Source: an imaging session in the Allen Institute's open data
# A motor cortex neuron earns water by bursting more readily, then pauses after each drink

While a mouse waits for water, a small patch of its motor cortex brightens in brief surges, about ten clear ones a minute. In this session one neuron in the patch controlled the water spout. At first that neuron joined about a third of these surges and seldom burst between them. After nine minutes of practice it joined two thirds, often burst between them too and stayed active for longer, and the rate of rewards nearly tripled. The surges themselves became no more frequent.

Each success then turned the patch over. Soon after water arrived, most of the patch quietened although the tongue kept working, while two of the 19 recorded cells lit up. The controlling neuron stayed quiet for about four seconds, straight through the tone announcing the next trial. All of this comes from one mouse on one day, and the mechanisms offered below are interpretations.

## The cells and the task

The cells lay 125 µm deep in primary motor cortex, in upper layer 2/3, of a 16-week-old female mouse, head-fixed under a two-photon microscope. This layer combines sensory and long-range input and passes it to the output neurons of layer 5. The mouse carried the red calcium indicator jRGECO1a under the Thy1 promoter, which labels cortical pyramidal neurons (Dana et al., 2018), so the cells are presumably excitatory. Its noradrenaline axons had also been targeted with a green indicator. The records do not say which colour was measured, but the 19 hand-picked regions were the size of cell bodies, 7 to 15 µm across, and I do not read them as a measure of noradrenaline.

Each trial began with the spout withdrawing and a tone. Whenever one chosen cell, the conditioned neuron, grew brighter than a fixed threshold, the spout stepped closer, and the brighter the cell the faster it came. If it travelled 6 mm within 10 seconds, a lick released water. The next tone came three seconds after the water. The mouse succeeded on 98 of 167 trials in 27 minutes. Its earlier training is not documented in these records.

Activity is given as the percentage by which a cell's fluorescence exceeded its resting level. The threshold lay about 75% above rest. A burst is an excursion of the conditioned neuron that passed 60%. "Early" means trials 1 to 50 and "late" means trials 51 to 150, a division chosen after seeing the behaviour.

Six cells had strong signals of their own: the conditioned neuron, three that I call lick cells and two that I call water cells. The other 13 mostly rose and fell together, and I call their average the background. It probably includes much light from surrounding axons and dendrites, so it is best read as the general activity of the local tissue. A surge is a rise of the background past 22%.

## One neuron pulled away from its neighbours

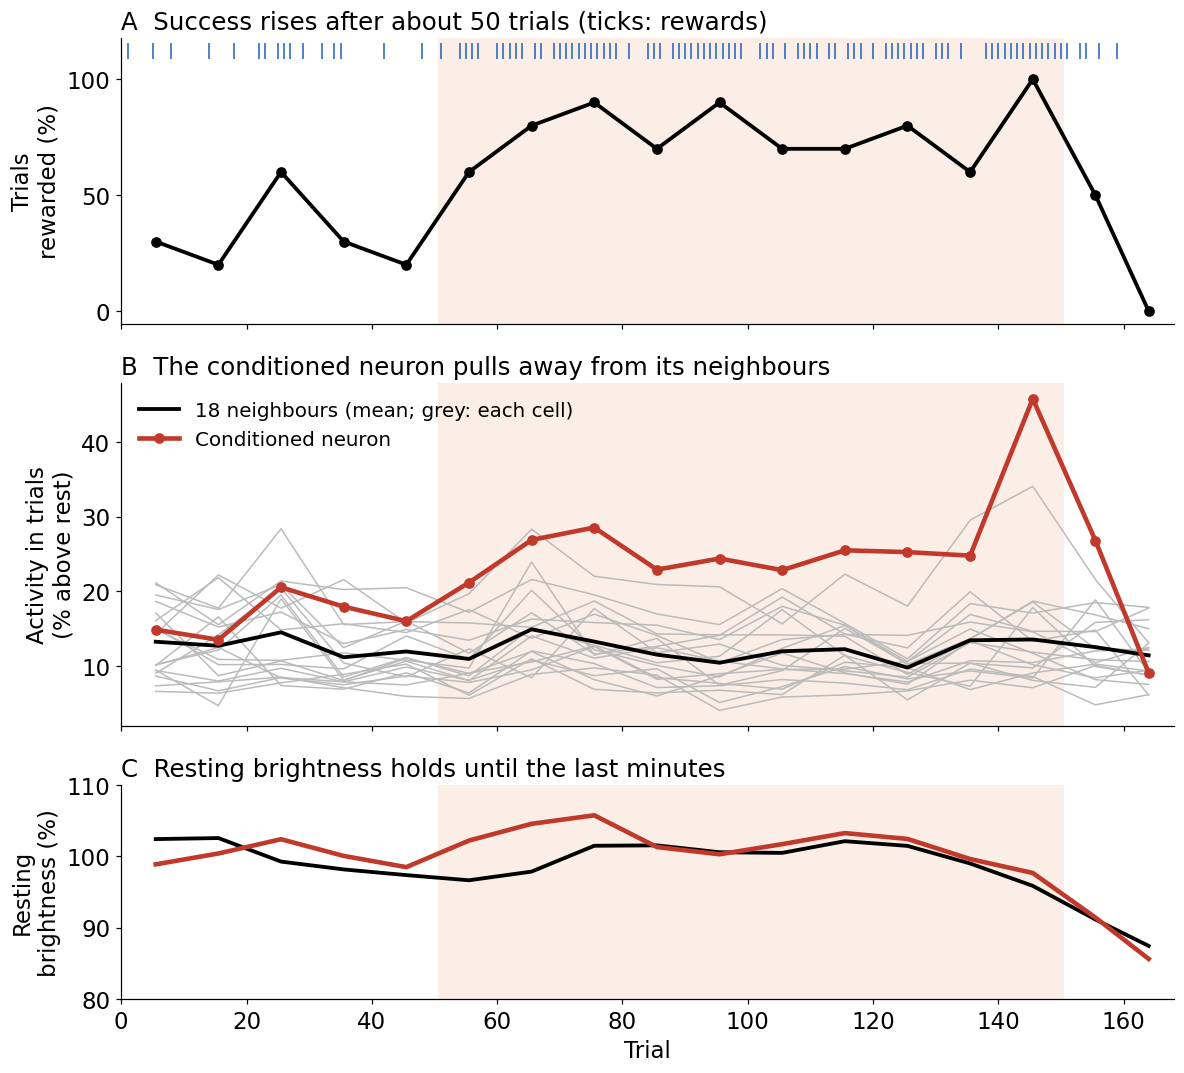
Success held at 32% through both the first and the second 25 trials. It then rose to 77% over the next hundred (shaded in the figure), and rewards went from 1.8 to 5.0 a minute. The threshold never changed. Successful trials were not reliably quicker, at a median of 5.6 seconds early and 5.0 late. The gain came mainly from fewer failures.

The conditioned neuron's average activity during trials rose from 16% to 26%, and its time above threshold from 6% to 15%. Its 18 neighbours averaged 13% early and 12% late, and none of them rose significantly. The largest gain among them, 4 points, belonged to the cell most closely correlated with the conditioned neuron. In the second before water, all 18 were actually less active late than early, falling on average from 38% to 26%. Less anticipatory licking accounts for about a third of that fall.

A general rise in arousal should have lifted the neighbours too. Drift does not explain the gain either, since the conditioned neuron's resting brightness changed by only 2%, and the brain moved no more late than early. Learning is the natural reading, though there was no control in which the spout ignored the cell. Rapid change confined to a few cells is the published result for this task (Daie et al., 2026, a preprint). This session adds a view of how the change was expressed.

## It burst more readily, within surges and between them

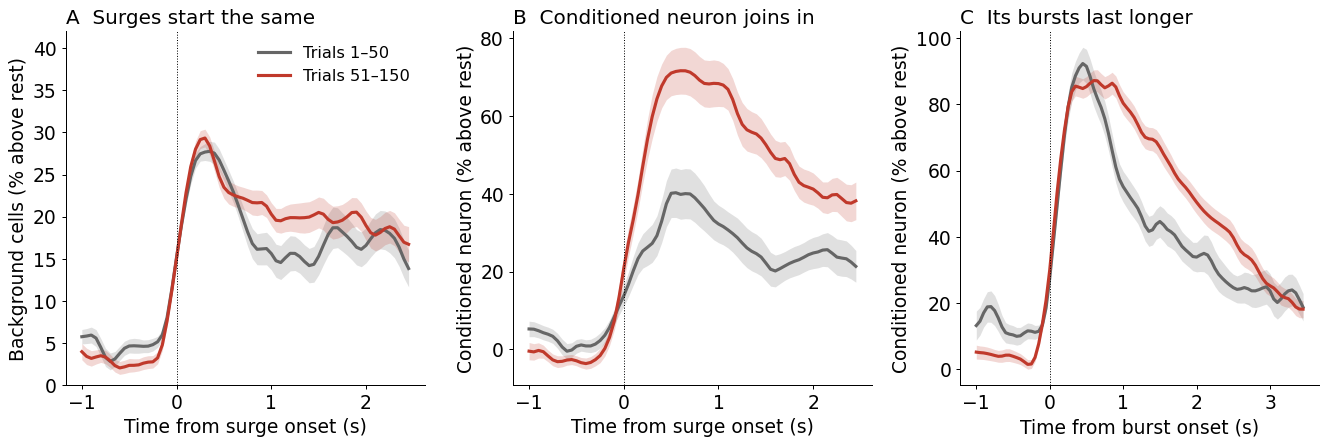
The conditioned neuron usually burst as the tissue around it stirred. The background was already rising at the start of 86% of 139 well-separated bursts, against 47% of randomly chosen moments. It led by about 0.15 seconds, which need not mean that it drove the neuron. The spout's first step came about 0.4 seconds into the burst and the first lick after about 1.3 seconds. The background therefore rose before there was any spout movement to respond to.

Many surges passed without a burst, and fewer did so after practice. During quiet waiting, away from licks, spout movement and recent water, the background surged 9.8 times a minute early and 10.5 times late. The surges began at the same size, 25% above rest, partly because size defines them (panel A; shading in the line plots is the standard error). The conditioned neuron burst in 19 of 52 early surges and in 40 of 59 late ones, a rise from 37% to 68% (p = 0.001). For the largest surges alone the rise was smaller and uncertain, from 51% to 70%. The neuron's average activity in the first second of a surge went from 32% to 60% (panel B). No neighbour gained more than 10 points.

The change was not confined to surges. Bursts within them rose from about four to seven a minute of quiet waiting, but bursts between them rose from about one to seven. Nine in ten of those between surges still rode on a smaller rise of the background. The neuron thus became readier to fire in general, and no longer needed a large local event to do so.

The bursts also lengthened, from a median of 1.5 to 2.3 seconds. Their first 0.7 seconds were equally strong early and late, and their peaks grew only from 97% to 107% (panel C). The neuron could produce a full-sized burst from the outset. It came to do so more often and to sustain it, perhaps helped by feedback from the spout, which was moving by then.

Daie and colleagues found that learning this task alters connections within layer 2/3, which could let the same local event drive one cell harder. Greater excitability would look similar here. So would a change in behaviour: the surges may accompany small movements, and the mouse may have come to favour the movement this neuron prefers. No video was available to decide.

## A fixed sequence surrounded each reward

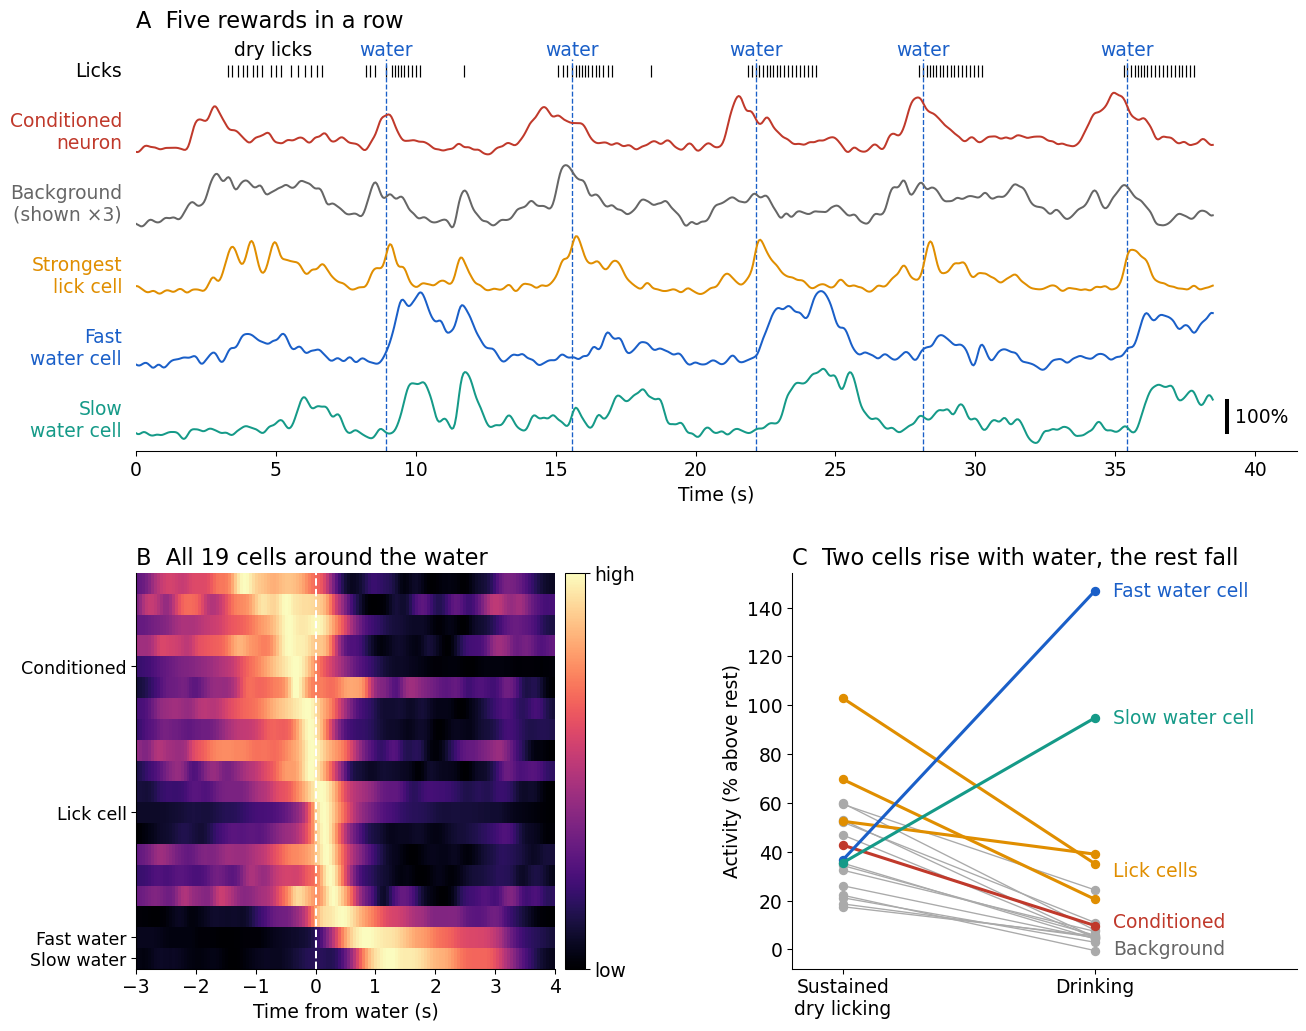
Every success ran through much the same order (panel A shows five; in panel B each row is one cell, scaled to its own range). The conditioned neuron peaked 0.3 seconds before the water, as the task more or less requires. The three lick cells peaked 0.15 to 0.45 seconds after it. The strongest reached 164% and responded on all 98 rewards. It was already climbing before the water came, and climbed earlier when licking began earlier, which ties it to the tongue's approach.

The water cells came last. The fast one reached half its peak 0.25 seconds after the water, peaked at 166% and responded on 97 rewards. The slow one reached half its peak at 0.6 seconds, peaked at 98% and responded on 83. Both stayed above half height for just over three seconds after the water, until shortly after the spout withdrew.

The sequence did not have to be learned that day. It was present in the first 16 rewards. Between the first and second halves of the rewards, the cells' peak times moved by a median of 0.1 seconds, and the six strong cells kept nearly identical time courses (correlations of 0.94 to 0.99). Most likely each cell is tied to a familiar stage of getting a drink, and the sequence reflects the order of those stages. It need not mean that one cell drives the next.

No cell was entirely flat around the water, but shared light makes that easy to overstate. Beyond the shared signal, 12 background cells had only small responses of their own, and one had none detectable. That cell was far from silent. It produced 19 large transients, of which four fell near a reward, where about three would by chance. Whatever drove it was not measured here.

## Dry licking and drinking engaged different cells

The mouse often licked the spout before it had come far enough to give water. More than 30 episodes of sustained dry licking can be set against drinking, one to two seconds after water. The tongue was busy in both, at 5.4 and 6.7 licks a second, but the cortex was in very different states (panel C above).

The fast water cell averaged 36% during dry licking and 148% during drinking. The slow one averaged 32% and 95%. The other 17 went the opposite way, though 13 of them largely report one shared signal and the weakest lick cell's fall was marginal. The strongest lick cell fell from 105% to 35%. The background fell from 36% to 6%, slightly below even its level during waiting. Half of the background's fall was complete half a second after the water, when licking was at its fastest.

So the number of licks says little about activity in this patch. Most of it was engaged while the mouse was trying to get water and disengaged once it had some. Posture probably contributes. Dry licks were aimed at a more distant spout, and the brain sat about 1.6 µm from its position during drinking, mostly sideways. Brain position could account for up to two thirds of the background's difference, but little of the water cells'. A purely optical artefact is unlikely, because a lasting 4 µm sideways shift just after the task changed the background by only 3%. More plausibly, straining for the spout both moved the brain and drove the cells.

My guess is that cortex is needed to aim an effortful reach of the tongue, and can step back once brainstem circuits take over rhythmic drinking. The water cells might signal success, or fluid in the mouth, or swallowing. There is precedent on both sides. Outcome signals have been reported in layer 2/3 of mouse motor cortex (Levy et al., 2020, as summarised by Viaro et al., 2025), while much apparent reward activity in rat prefrontal cortex follows consumption itself (Horst and Laubach, 2013).

## The pause after water outlasted the next tone

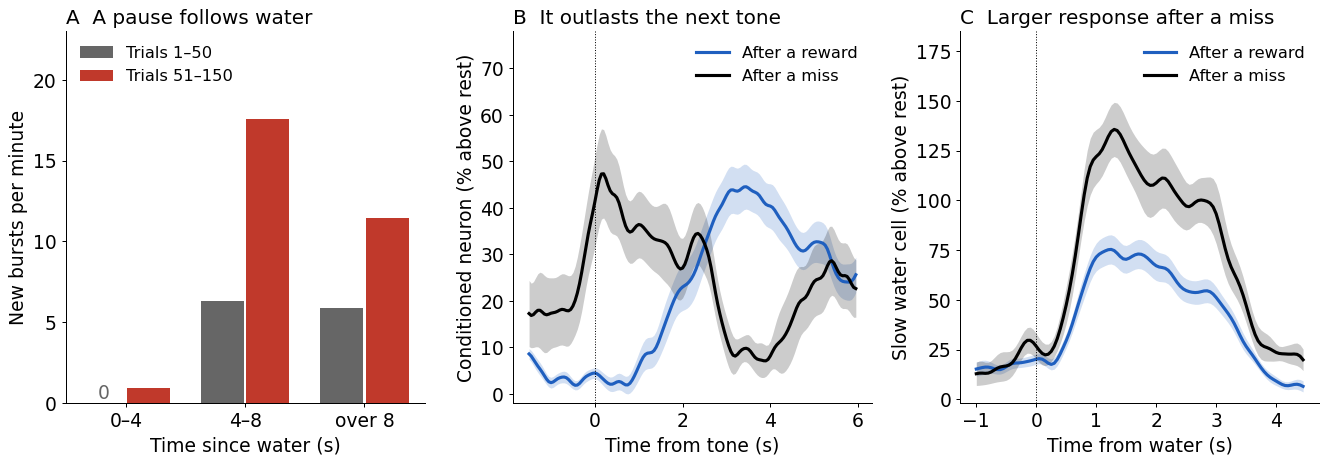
After a reward the conditioned neuron almost never began a new burst for four seconds. Late in the session, counting only time when it was not already bursting, it started 0.9 bursts a minute in that period. The rate was 17.6 over the next four seconds and 11.5 thereafter (panel A). The pause was there early too, when no bursts began in a period that should have held about six. Practice changed what followed the pause: the median wait from water to the next burst shrank from 16 seconds to 6.

The pause was not this neuron's alone, since background surges fell to about a quarter of their usual rate in the same four seconds. Fatigue after firing may add to it. Another burst followed within 2.5 seconds after 8 of 28 unrewarded bursts and after only 2 of 74 rewarded ones, but the rewarded bursts were about twice as large, and most quick repeats followed small ones.

Because the next tone came three seconds after the water, it fell inside the pause. In the first second of a late trial the conditioned neuron averaged 3% if the previous trial had been rewarded, and 41% if it had been missed (panel B). The start of the trial still reached the patch, lifting the background by 5 points after a reward. The conditioned neuron did not follow, and its next burst came a median of 3.2 seconds after the tone.

Even after a miss, the tone was a weak trigger. Of the 12 such trials that opened with a burst, seven inherited one already under way. Overall, only 9 of 100 late trials started a new burst around the tone. The previous outcome thus set when the neuron fired, but hardly whether the trial succeeded: 78% did after a reward and 75% after a miss.

The neuron seems to have been paced more by the cycle of drinking than by the cue. Its pause roughly matches the time the water cells stayed active, so local inhibition recruited by those cells is one candidate, although their larger responses were not followed by longer pauses. A mouse that simply finishes swallowing before it tries again would produce the same timing.

## One water cell responded more after a miss, or a long wait

The slow water cell did not treat all rewards alike. In the late trials its response averaged 110% when the previous trial had been a miss, and 65% when it had been a success (18 and 59 rewards, p = 0.002; panel C above). The mouse licked equally in the two cases, 12.9 and 12.7 times in two seconds. The fast water cell showed no reliable difference over the same trials, at 150% against 131%.

The two cells also varied largely independently from one reward to the next (correlation 0.26). They are evidently more than two copies of a single drinking signal.

A larger response after failure is what a signal of unexpected reward would give. But a miss always lengthened the gap since the last drink, from a median of 8 seconds to 22, so recovery from adaptation or a drier mouth fits equally well. The size of the response did not predict how quickly the next trial was won. This is a single cell, noticed among several examined, and it gives no evidence of acting as a teaching signal.

## Control vanished just after its peak

The conditioned neuron did its best work near the end. Between trials 138 and 153 it averaged 43%, and the mouse won 15 of 16 trials. A minute later the successes stopped, and the final eight trials, the last of them cut short, all failed. During those the neuron averaged 9% and burst once. The background surged at only about half its earlier rate, and the neuron joined at most one of seven surges.

Part of this was probably optical. The tissue had drifted about 3 µm and the cells had dimmed by a median of 12%, the conditioned neuron by 14%, which put the fixed threshold further out of reach. Yet with its brightness restored, its activity on seven of those eight trials would still have fallen short of the weakest successful trial, and the other would have been borderline.

There were also signs of fading motivation. Licks per reward had declined from about 14 over the first 20 rewards to about 10 over the last 20. Both water cells had weakened, by 18% and 34% between the first and last thirds of the rewards, though rewards had also come closer together.

My guess is that a nearly sated mouse stopped trying just as the task became harder, but eight trials cannot separate the two. If so, the neuron's new readiness to burst was not an automatic property of the cell. Whatever changed during those minutes of practice, its expression may have depended on the mouse still working for water.

